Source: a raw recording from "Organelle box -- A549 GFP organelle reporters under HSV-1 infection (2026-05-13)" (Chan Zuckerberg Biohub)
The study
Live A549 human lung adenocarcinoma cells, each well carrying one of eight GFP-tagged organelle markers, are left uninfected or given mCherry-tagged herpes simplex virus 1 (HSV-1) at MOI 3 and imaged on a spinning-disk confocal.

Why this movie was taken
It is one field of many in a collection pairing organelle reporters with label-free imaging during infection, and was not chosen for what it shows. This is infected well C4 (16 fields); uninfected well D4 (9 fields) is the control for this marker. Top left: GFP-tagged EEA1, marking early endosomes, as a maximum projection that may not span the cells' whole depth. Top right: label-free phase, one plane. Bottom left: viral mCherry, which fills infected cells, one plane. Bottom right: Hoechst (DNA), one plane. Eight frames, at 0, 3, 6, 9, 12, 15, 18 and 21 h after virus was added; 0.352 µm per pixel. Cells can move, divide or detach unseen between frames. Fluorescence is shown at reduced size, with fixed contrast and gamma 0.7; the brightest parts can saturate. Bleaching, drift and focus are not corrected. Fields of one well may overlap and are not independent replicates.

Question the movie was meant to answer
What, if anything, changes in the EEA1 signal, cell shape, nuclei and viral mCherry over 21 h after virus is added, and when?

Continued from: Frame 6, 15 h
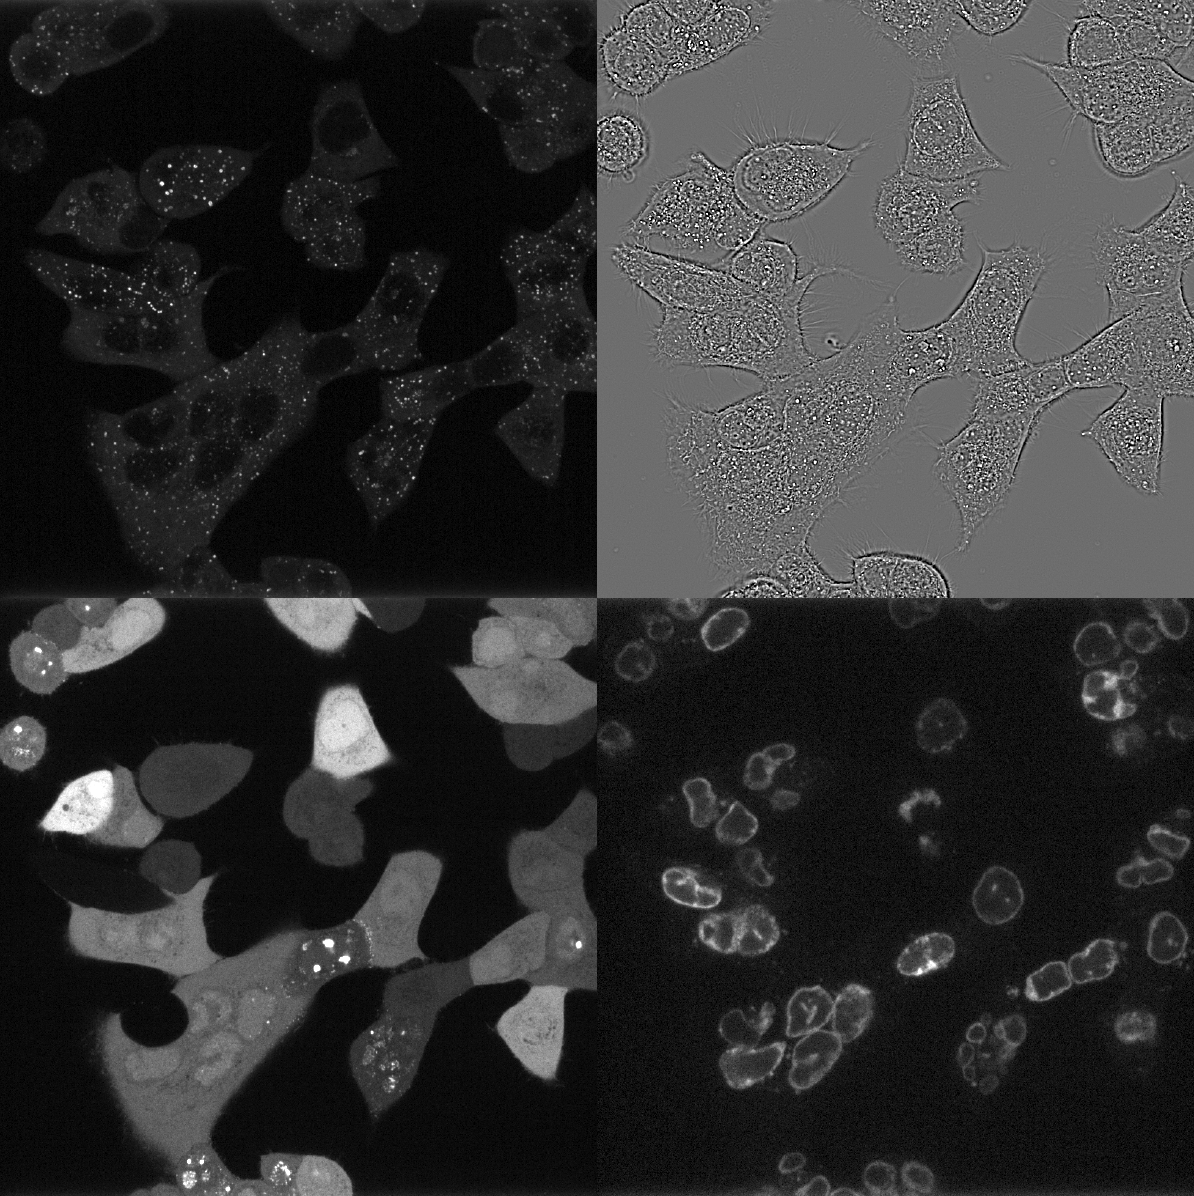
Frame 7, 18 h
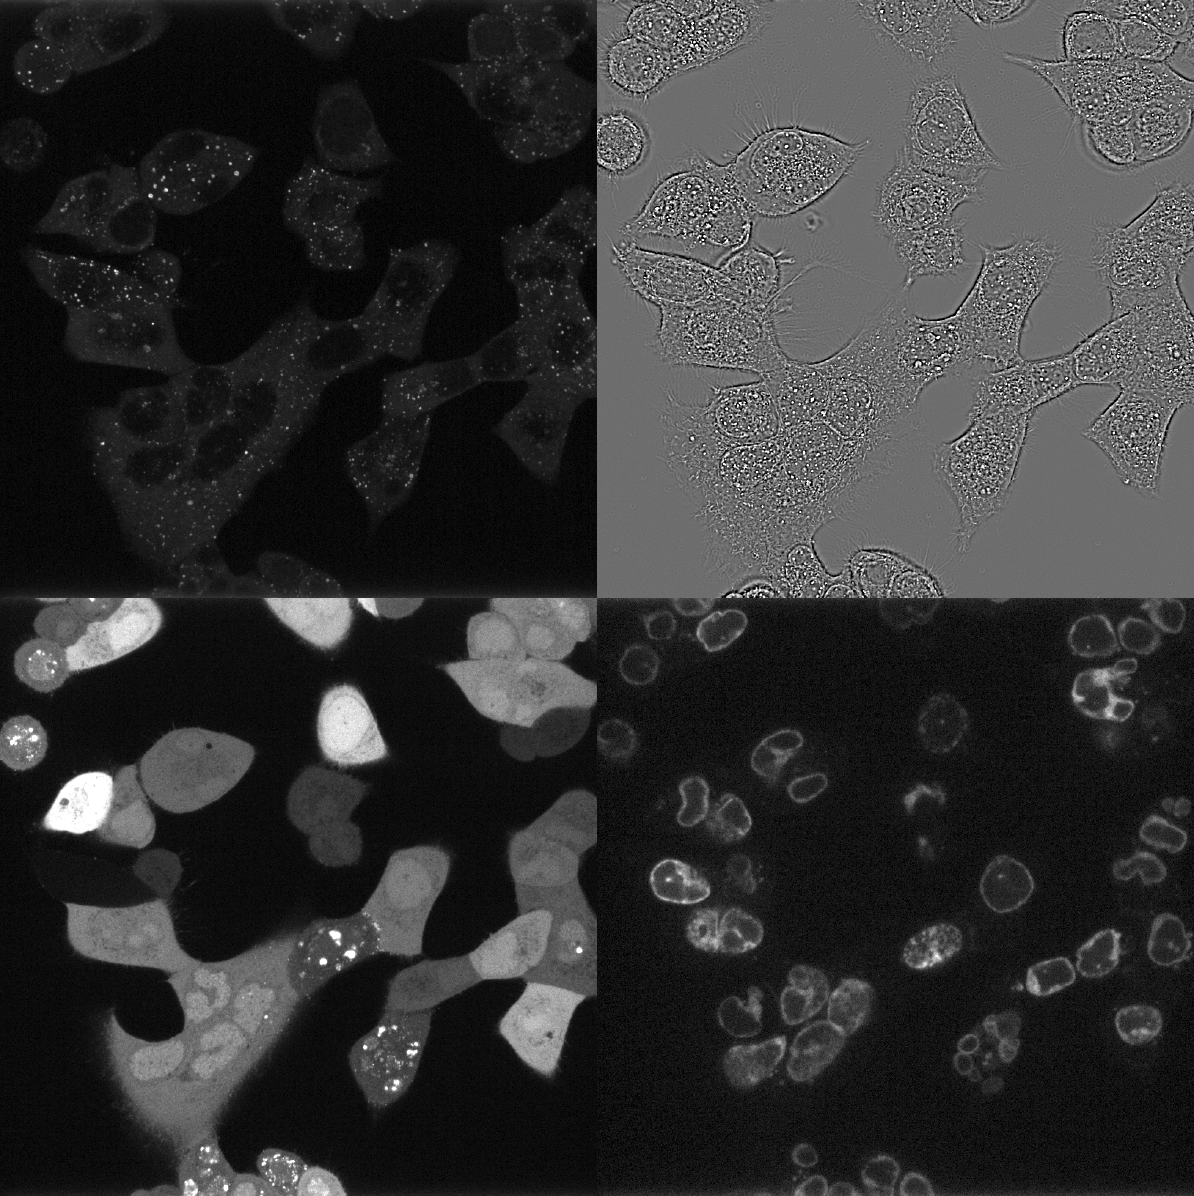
The virus's late programme now shows more in reporter distribution than in cell shape. In the fused-looking body, mCherry is more concentrated in granular, curved nuclear domains, about one and a half times the surrounding cytoplasm, consistent with reporter in or around replication compartments. DNA rims there look soft and the spindle cell's DNA looks speckled, while nuclei in the right-hand chain stay crisp; a plane grazing the nuclear surface could produce this, so it is weak evidence of new chromatin change. The cell with several small nuclei beyond the spindle cell has gained larger, brighter mCherry foci, probably growing assemblies or aggregates of tagged viral protein.

The oval cell brightens further in mCherry while its EEA1 puncta become fewer and dimmer, supporting a lag between viral expression and endosome loss. Puncta also weaken in the elongated mCherry-negative cell. Uninfected endosomes do not dim over these hours, so bleaching alone is a poor explanation; the loss probably belongs to the infected culture without needing detectable reporter in the same cell, through silent infection or signals from neighbours.

The dark bay in the fused body is occupied by a cell with its own nucleus and a few EEA1 puncta, so the fusion there is selective. It too is losing puncta without visible mCherry. The paired-lobe cell remains dim in mCherry, still fitting stalled expression.

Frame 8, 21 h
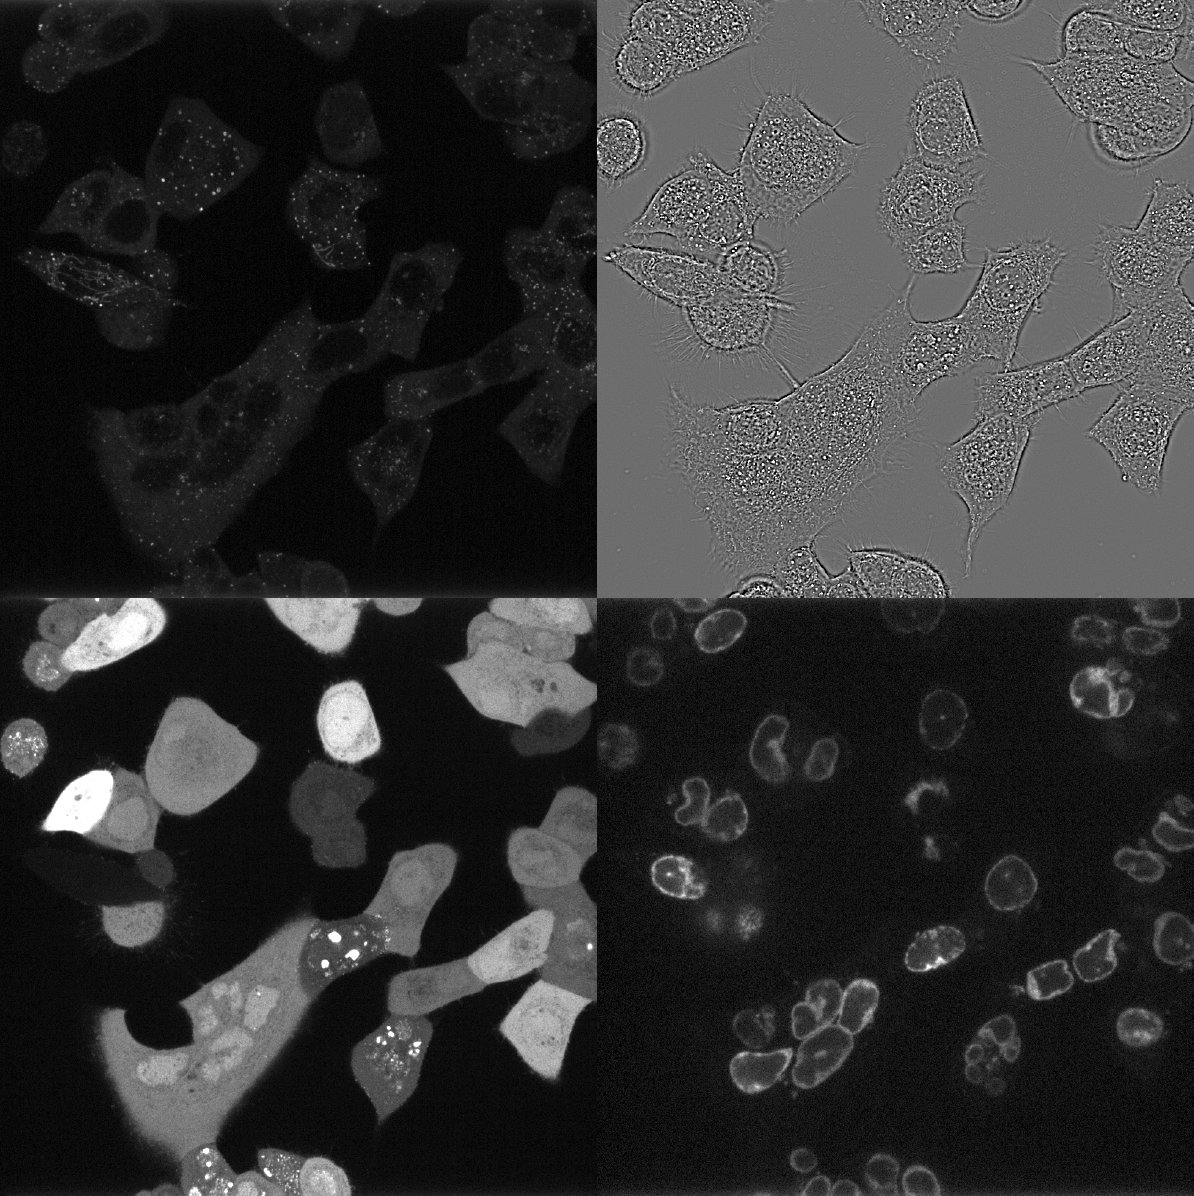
The clearest change is in the elongated, nearly mCherry-negative cell, whose EEA1 has gone from mostly separate puncta to a branching network of thin lines around the nucleus and along its long axis. Shorter lines appear in the lower lobe of the dim paired-lobe cell and at the right-hand island's edge. Phase shows no surface folds matching the network, so tubulated endosomes, or endosomes lined up on bundled microtubules, are the better reading. In HSV-1-infected cells lacking the fission factor CHMP4C, recycling endosomes tubulate extensively (PMC8262985), so impaired fission is one possibility. Absent reporter does not exclude infection; this could be a viral or a stress response.

The mCherry-positive cell below it has released most of its contact with the fused body and rounded, leaving retraction fibres and a thin tether. The oval cell has instead flattened and spread while keeping bright EEA1 puncta, so adhesion loss remains cell-specific and viral expression does not abolish endosomes.

In the fused body the nuclei keep their places, with sharp DNA rims and mCherry-rich domains. Across the field, punctate EEA1 per cell area is now almost 90% below its 0 h level, against 10-20% in uninfected fields, while diffuse EEA1 has fallen only slightly more than in uninfected cells. Infection therefore probably strips EEA1 from membranes or removes endosomes; what survives in several strongly infected cells is mostly dim clumps beside the nucleus.

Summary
EEA1 marks early endosomes, where A549 cells sort internalised cargo; HSV-1 expresses genes and replicates DNA in the nucleus. At 0 h the cells formed flat islands with scattered EEA1 puncta, textured nuclei and no mCherry. By 3 h some had rounded, a few with DNA at the nuclear rim, and two showed a trace of mCherry. By 6 h the sheet had broken into contracted cells with retraction fibres, mCherry was clear in about five, and EEA1 puncta were already thinning across the field. Expression reached most cells by 9 h and nearly all by 12 h, at very different levels. DNA rims became widespread, consistent with viral replication compartments displacing chromatin. A large multinucleate body was present by 9 h; mCherry was slightly enriched in its nuclei by 12 h and clearly so by 18 h. Contraction was partly reversible: the isolated sphere had respread by 12 h and the oval cell by 21 h. EEA1 puncta faded unevenly between cells, leaving dim juxtanuclear clumps in several strongly infected cells from 15 h and lines in a few others at 21 h. Most cells were still attached at 21 h. Uninfected cells kept spreading, multiplying and holding dense puncta.

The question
This movie, read against uninfected fields, answers most of it. The order is clear: contraction, first DNA rims and the first mCherry trace by 3 h, sheet breakup and plain mCherry at 6 h, widespread expression by 9-12 h, with nuclear mCherry domains from 12 h. Uninfected fields neither contracted nor developed widespread rims, so these changes accompany infection, although contraction in a given mCherry-negative cell could still be stress. Punctate EEA1 fell by about 40% between 3 and 6 h, and per cell area was almost 90% lower at 21 h than at 0 h; two other infected fields agree, while three uninfected fields lost only 10-20%, most of it in the first 3 h. Bleaching alone therefore cannot explain the loss, and diffuse EEA1 fell only slightly more than in uninfected cells. Blocking PI3P synthesis is known to release EEA1 from endosomes (PMC8946653), so a similar release is plausible, but loss of endosomes or of new protein synthesis would also fit. The link to reporter is loose: the triangular cell lost its puncta as mCherry surged, the oval cell kept many while positive, and the nearly negative elongated and bay cells dimmed too. These are fields of one infected and one uninfected well.

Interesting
1. The lower-left body shares even mCherry among clustered nuclei, yet a nucleated cell in its bay stays dark (9-21 h). Infected cells may fuse selectively, perhaps through viral glycoproteins. Fusion is likely but unproven, since nuclei can gather in one plane. Test with mixed cytoplasmic dyes, membrane staining and glycoprotein B-null virus.

2. The elongated cell has peripheral DNA but almost no mCherry, and its EEA1 forms a branching network at 21 h; shorter lines appear in the dim paired-lobe cell and at the right-hand island's edge. This could be abortive or reporter-silent infection with endosome tubulation, or stress aligning endosomes on microtubules. The lines are clear and match no surface folds; their cause is uncertain. Test with ICP4 and ICP8 staining, tubulin labelling and higher-resolution 3D imaging.

3. Some cells, including the spindle cell from 6 h and the cell with many small nuclei by 9 h, hold mCherry in bright foci, while others brighten diffusely. This may reflect assembly sites, aggregates or different infection outcomes. The difference persists to 21 h, but its meaning is speculative. Test with capsid staining, correlative electron microscopy and tracking of single-cell viral yield.

